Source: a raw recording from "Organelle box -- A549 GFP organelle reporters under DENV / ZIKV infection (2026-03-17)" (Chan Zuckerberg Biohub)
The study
Live A549 human lung adenocarcinoma cells, each well carrying one GFP-tagged organelle marker (NPM1, H2BC21, ACTB, SLC3A2 or G3BP1), were imaged in 3D every 6 h on a spinning-disk confocal in two uninfected wells, a Dengue-virus well and a Zika-virus well.

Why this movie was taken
It is one uninfected control field (well A4) in a systematic collection; with this marker there are 17 uninfected fields (wells A4, B4) and 9 Dengue fields (well C4). Nobody chose it for what it shows. Left panel: GFP-SLC3A2, a plasma membrane marker, as a maximum projection that may not span the cells' whole depth, reduced in size, gamma 0.7, fixed contrast; the brightest parts can saturate. Right panel: the same field in label-free phase, one plane, reconstructed from brightfield. 0.353 µm per pixel. There are only 5 frames, at 0, 6, 12, 18 and 24 h after the first, so cells can move, divide or detach unseen between frames. No correction for bleaching, drift or focus was added. Predicted nucleus and membrane channels are not shown. Fields of one well may overlap and are not independent replicates.

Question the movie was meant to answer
Without virus, what do cell number, shape, arrangement and the SLC3A2 signal look like over 24 h, as a baseline for infected wells?

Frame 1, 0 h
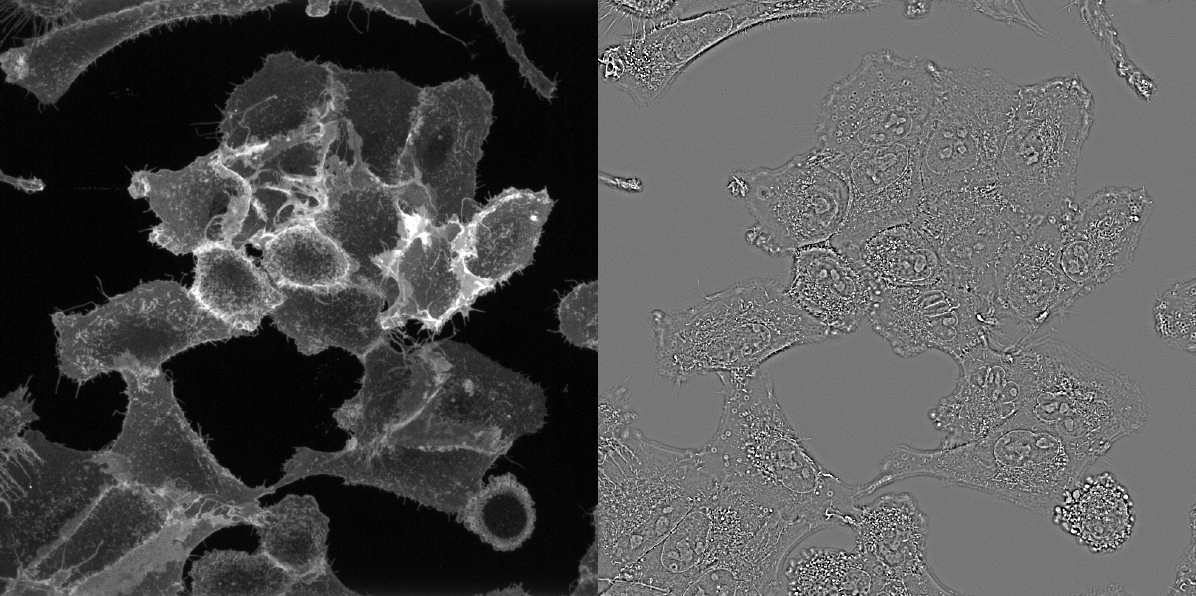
These A549 cells are lung carcinoma epithelial cells, growing here as a loose sheet. GFP marks SLC3A2 (CD98 heavy chain), a single-pass glycoprotein that, in other work, carries amino-acid transporters such as LAT1 to the plasma membrane and binds β-integrins, linking nutrient uptake to adhesion. Its signal therefore reports the cell surface, and this uninfected well shows how growth, movement and division alone remodel that surface over a day, the baseline for judging viral effects.

At the start the culture is subconfluent and well attached. Most cells are spread thin in islands, with nuclei and prominent nucleoli visible in phase, and bare substrate remains for them to move into. SLC3A2 outlines each cell, including fine filopodia or retraction fibres at free edges and short, curved protrusions, probably microvilli or small ridges, on the upper surface. It is brightest where neighbours meet and membranes fold, overlap or stand upright, so brightness there need not mean more protein per unit of membrane. Two compact cells within the central island have thick, bright rims and are probably taller. One cell at the lower island's edge has rounded up, with a coarsely granular or blebbed surface in phase; it could be entering mitosis, dying or detaching, and a single frame cannot decide.

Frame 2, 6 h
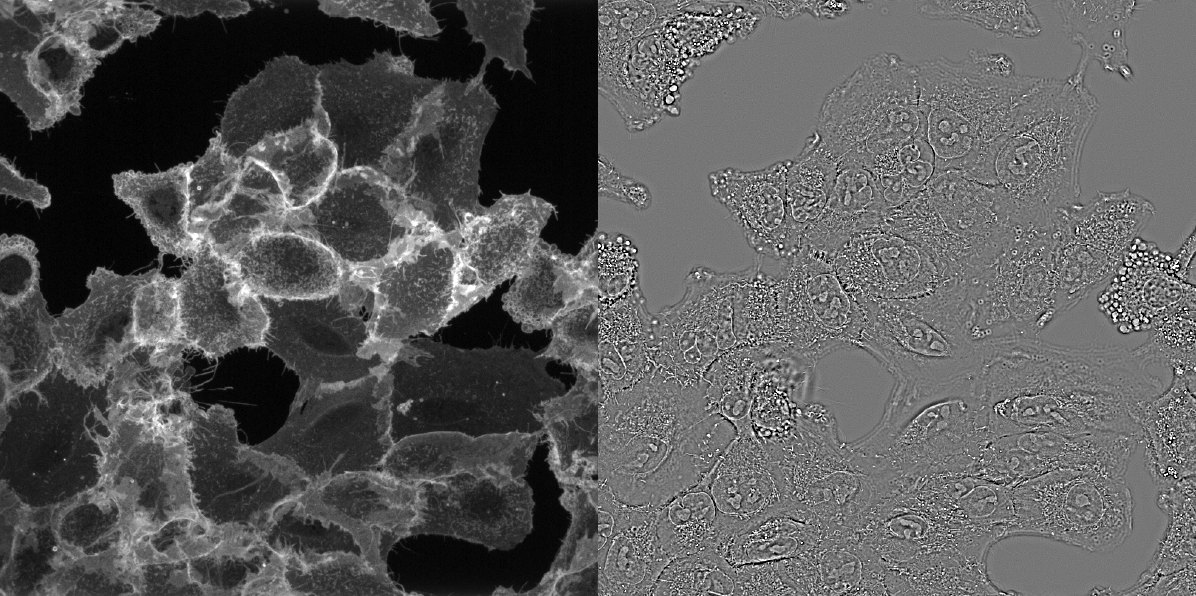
The uninfected cells have used the free substrate to spread and move, so the central and lower islands now join around a few gaps. Cells cover about three quarters of the field, up from just over half, but a wide bare strip still separates this sheet from the cells along the upper border. More nuclei lie in the field, probably through division as well as cells moving in from outside; six-hour gaps cannot separate these.

Several cells in the lower island are now flat, dim and nearly smooth in SLC3A2, while their neighbours stay bright. That contrast argues against bleaching alone. Spreading probably draws on membrane stored in folds and microvilli, leaving less membrane stacked in the projection, so dimming need not mean lost protein. Bright bands persist where cells meet or overlap.

The rounded, blebbed cell is gone and a flat cell with an intact nucleus occupies its former place: it may have respread, divided, moved or detached. At least two other cells, at free edges on opposite flanks of the sheet, now carry many small, membrane-bounded blebs. Both keep a nuclear outline, so neither is in the middle of mitosis. Blebbing can accompany spreading, division or death, so even this virus-free baseline includes such shapes.

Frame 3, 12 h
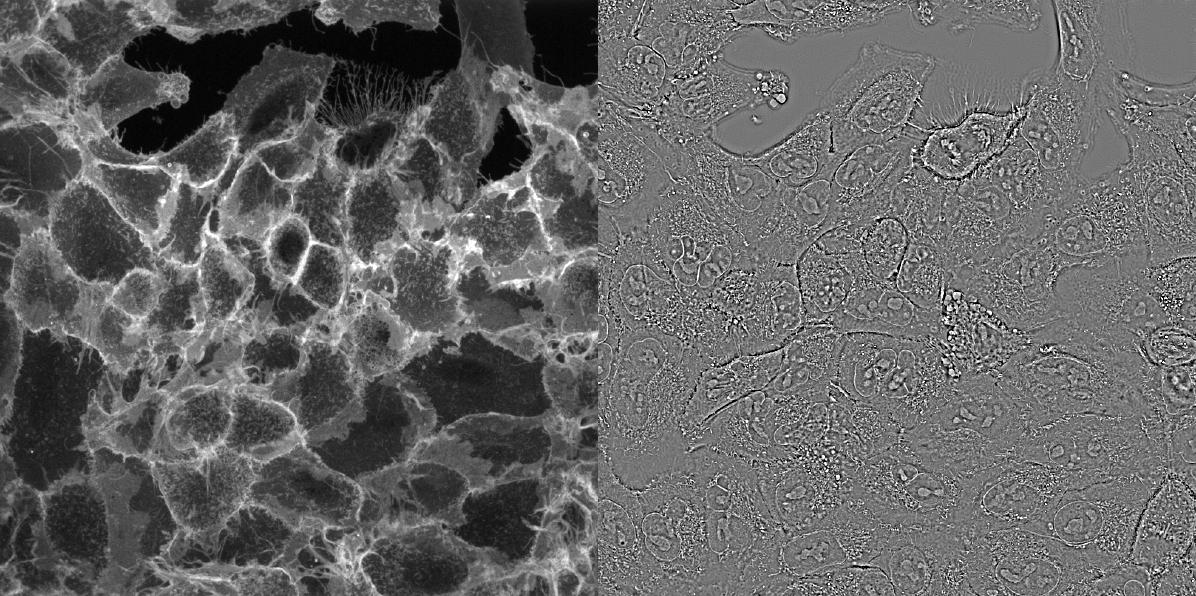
An uninfected cell is dividing at the upper free edge. Phase shows two parallel chromatin plates about 13 µm apart, with a clear zone between them and no nuclear outline or nucleoli, so this cell is in anaphase. It has drawn in from substrate covered by spread cells at 6 h, leaving a fan of long SLC3A2-bearing threads. These are probably retraction fibres: in other cells, focal adhesions disassemble at mitotic entry, which allows rounding and leaves such fibres [PMC9106588].

Around it, the cells have closed the gaps in the lower half and left side of the field, so about 93% is covered and bare substrate remains only along the upper edge, where another cell ends in a blebbed tip. Spreading, immigration and division probably all contribute to the crowding. Two compact, bright-rimmed cells share a straight boundary and could be sisters.

SLC3A2 now forms a network along cell borders, where side membranes stand upright. Broader, frayed bands are probably lamellae sliding over or under neighbours, so contact has not sealed every border into a neat junction. Dim, flat cells persist beside brighter ones. One central cell bears refractile spheres in phase and a honeycomb of SLC3A2 around small dark pits, probably blebs or vesicles crowding its surface.

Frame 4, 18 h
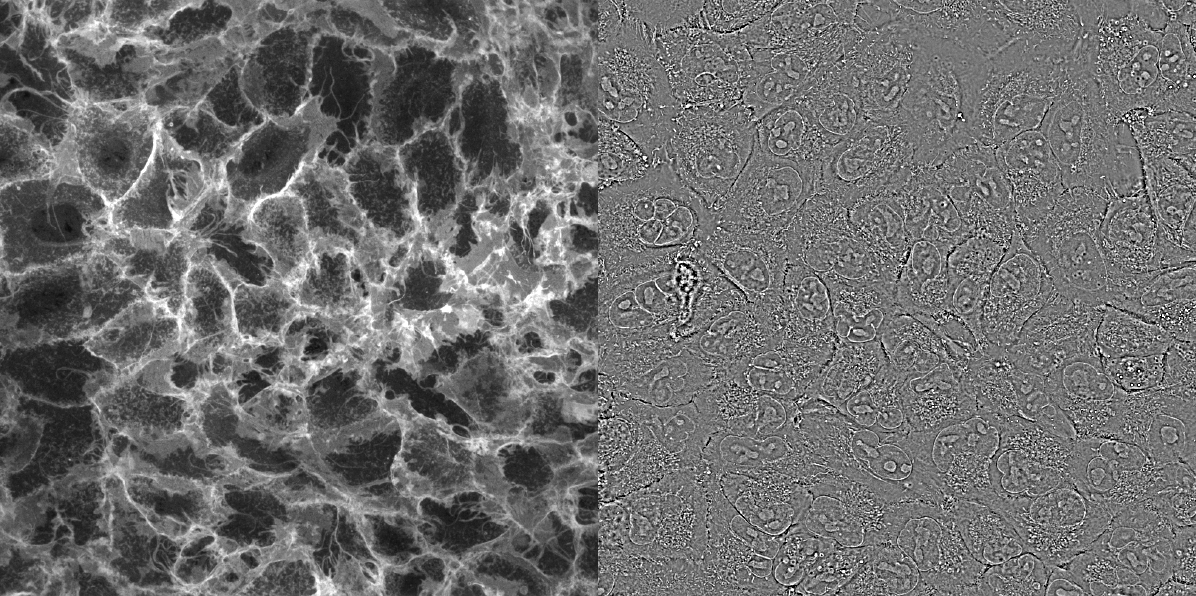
The uninfected cells have closed the last open substrate along the upper edge, so the sheet is now confluent across the field. Spread cells occupy the places of the dividing cell with its fan of threads and of the blebbed tip seen there at 12 h. Division therefore cost that edge no lasting cover, but six hours is too long to pick out the daughters. The compact, bright-rimmed pair can no longer be recognised either, leaving their relationship unsettled.

Confluence has not produced a tidy cobblestone. SLC3A2 now forms a denser, ragged mesh, with lamellae and long curved threads crossing neighbours' surfaces, some over nuclei. These are probably filopodia or retraction fibres from cells still sliding past one another, though a projection cannot say which lie above or below. The brighter mesh probably reflects more stacked membrane rather than more protein per area, and bleaching clearly does not dominate.

Phase shows intact nuclei and nucleoli in most cells, with no clear division figure. One refractile, granular body with little matching SLC3A2 is probably dead-cell debris.

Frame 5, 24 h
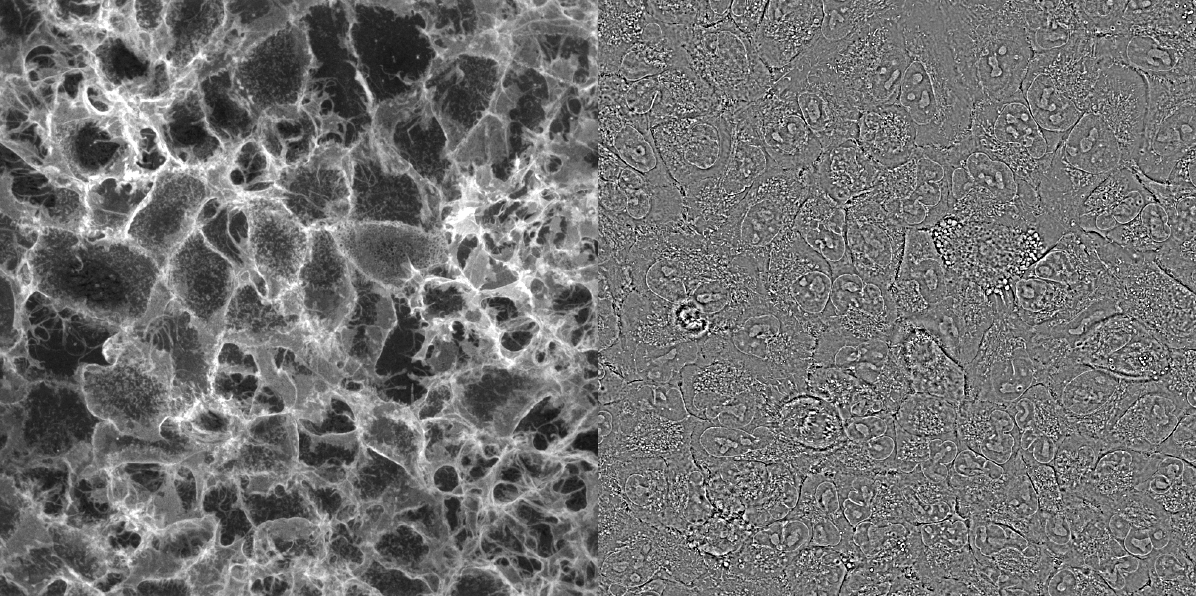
The uninfected sheet stays confluent but not static: its cells have moved and reshaped, so few outlines can be matched to 18 h, and division continues. One cell in the lower centre, with a thick, rounded rim, shows two chromatin plates about 7 µm apart in phase and no nuclear outline, as in early anaphase. Confluence has therefore not stopped the cell cycle here.

In the centre, several cells now have smoother, rounded-polygonal borders and finely stippled surfaces, while elsewhere SLC3A2 forms bright, overlapping strands around dark windows. Phase shows cells across these windows, so they are probably single membrane layers between neighbours' lamellae, not gaps in the sheet.

One elongated central cell carries many small dark pits across its SLC3A2 surface, much like a cell at 12 h, while its refractile spheres crowd toward its ends. The spheres may be blebs, whose membranes would make such a honeycomb, or vesicles or lipid droplets displacing the membrane; A549 cells can store lipid [PMC5085087]. Early degeneration is also possible. A second granular patch lies in the lower sheet, and the suspected debris persists as a rounder body.

Over 24 h, virus-free cells thus filled the substrate and kept dividing while strong SLC3A2 signal persisted, with blebs, granules and uneven brightness arising without infection.

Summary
A549 cells spread by pushing lamellae over free substrate, and they keep crawling, reshaping and dividing after they meet. SLC3A2 sits in their surface membrane, so its signal follows folds, overlaps and upright side walls. At 0 h the cells formed islands covering just over half the field, and one rounded, blebbed cell sat at an edge. By 6 h the central and lower islands had joined, covering about three quarters, and several lower cells had become flat and dim, probably as spreading drew out stored membrane folds. By 12 h open substrate remained only along the upper edge, where a cell in anaphase had drawn in and left a fan of probable retraction fibres. By 18 h the sheet was confluent, with a dense SLC3A2 mesh. At 24 h it was still confluent but rearranged, with smoother rounded-polygonal cells in the centre, overlapping strands elsewhere and another cell in anaphase. Division and probably immigration both added cells. Strong SLC3A2 signal persisted throughout.

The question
Partly answered. Without virus, nuclei rise from about 23 at 0 h to roughly 80 at 24 h, counted by eye; lobed nuclei make the later count approximate. Cells change from spread islands (0 h) to a partly joined sheet (6 h), a sheet open only at its upper edge (12 h) and then a crowded, overlapping one (18 and 24 h). SLC3A2 stays at the surface and grows into a brighter mesh, while dim, flat cells coexist with bright ones from 6 h. Rounded mitotic cells (12 and 24 h), blebs (0, 6 and 12 h), probable debris (18 and 24 h) and granular, pitted cells (12 and 24 h) also belong to the baseline. Six-hour gaps hide most division, death and migration, projection prevents protein measurement, and one field cannot represent the well.

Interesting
1. Nuclei more than triple within 24 h. A549 cells elsewhere had a mean time between divisions of 21 h [PMC4964947], which would give little more than a doubling. The two anaphases show that division contributes, but immigration probably adds many cells. Field drift was under 3 µm from 0 to 6 h and could not be measured reliably later. The rise is fairly certain, its causes are not apportioned. Nuclear tracking at 10-minute intervals over a wider area would separate these.

2. Confluent cells keep overlapping lamellae and threads (18 and 24 h) instead of settling into a cobblestone. Weak contact inhibition or immature junctions could explain this. Overlap is likely, but a projection cannot prove it. Full z-stacks of mosaic cultures with two membrane colours, plus E-cadherin and ZO-1 staining, would test it.

3. Single cells at 12 and 24 h combine refractile spheres with a pitted SLC3A2 surface. Packed blebs like those at 6 h, lipid droplets or vacuoles could produce this, or the cells may be degenerating. The pits and spheres occur in the same cells, but they were not shown to coincide one for one, and the spheres' identity is a guess. Neutral-lipid and LysoTracker dyes with a caspase reporter, followed over time, would distinguish them. Because these cells arise without virus, granules in infected wells cannot by themselves be called viral.

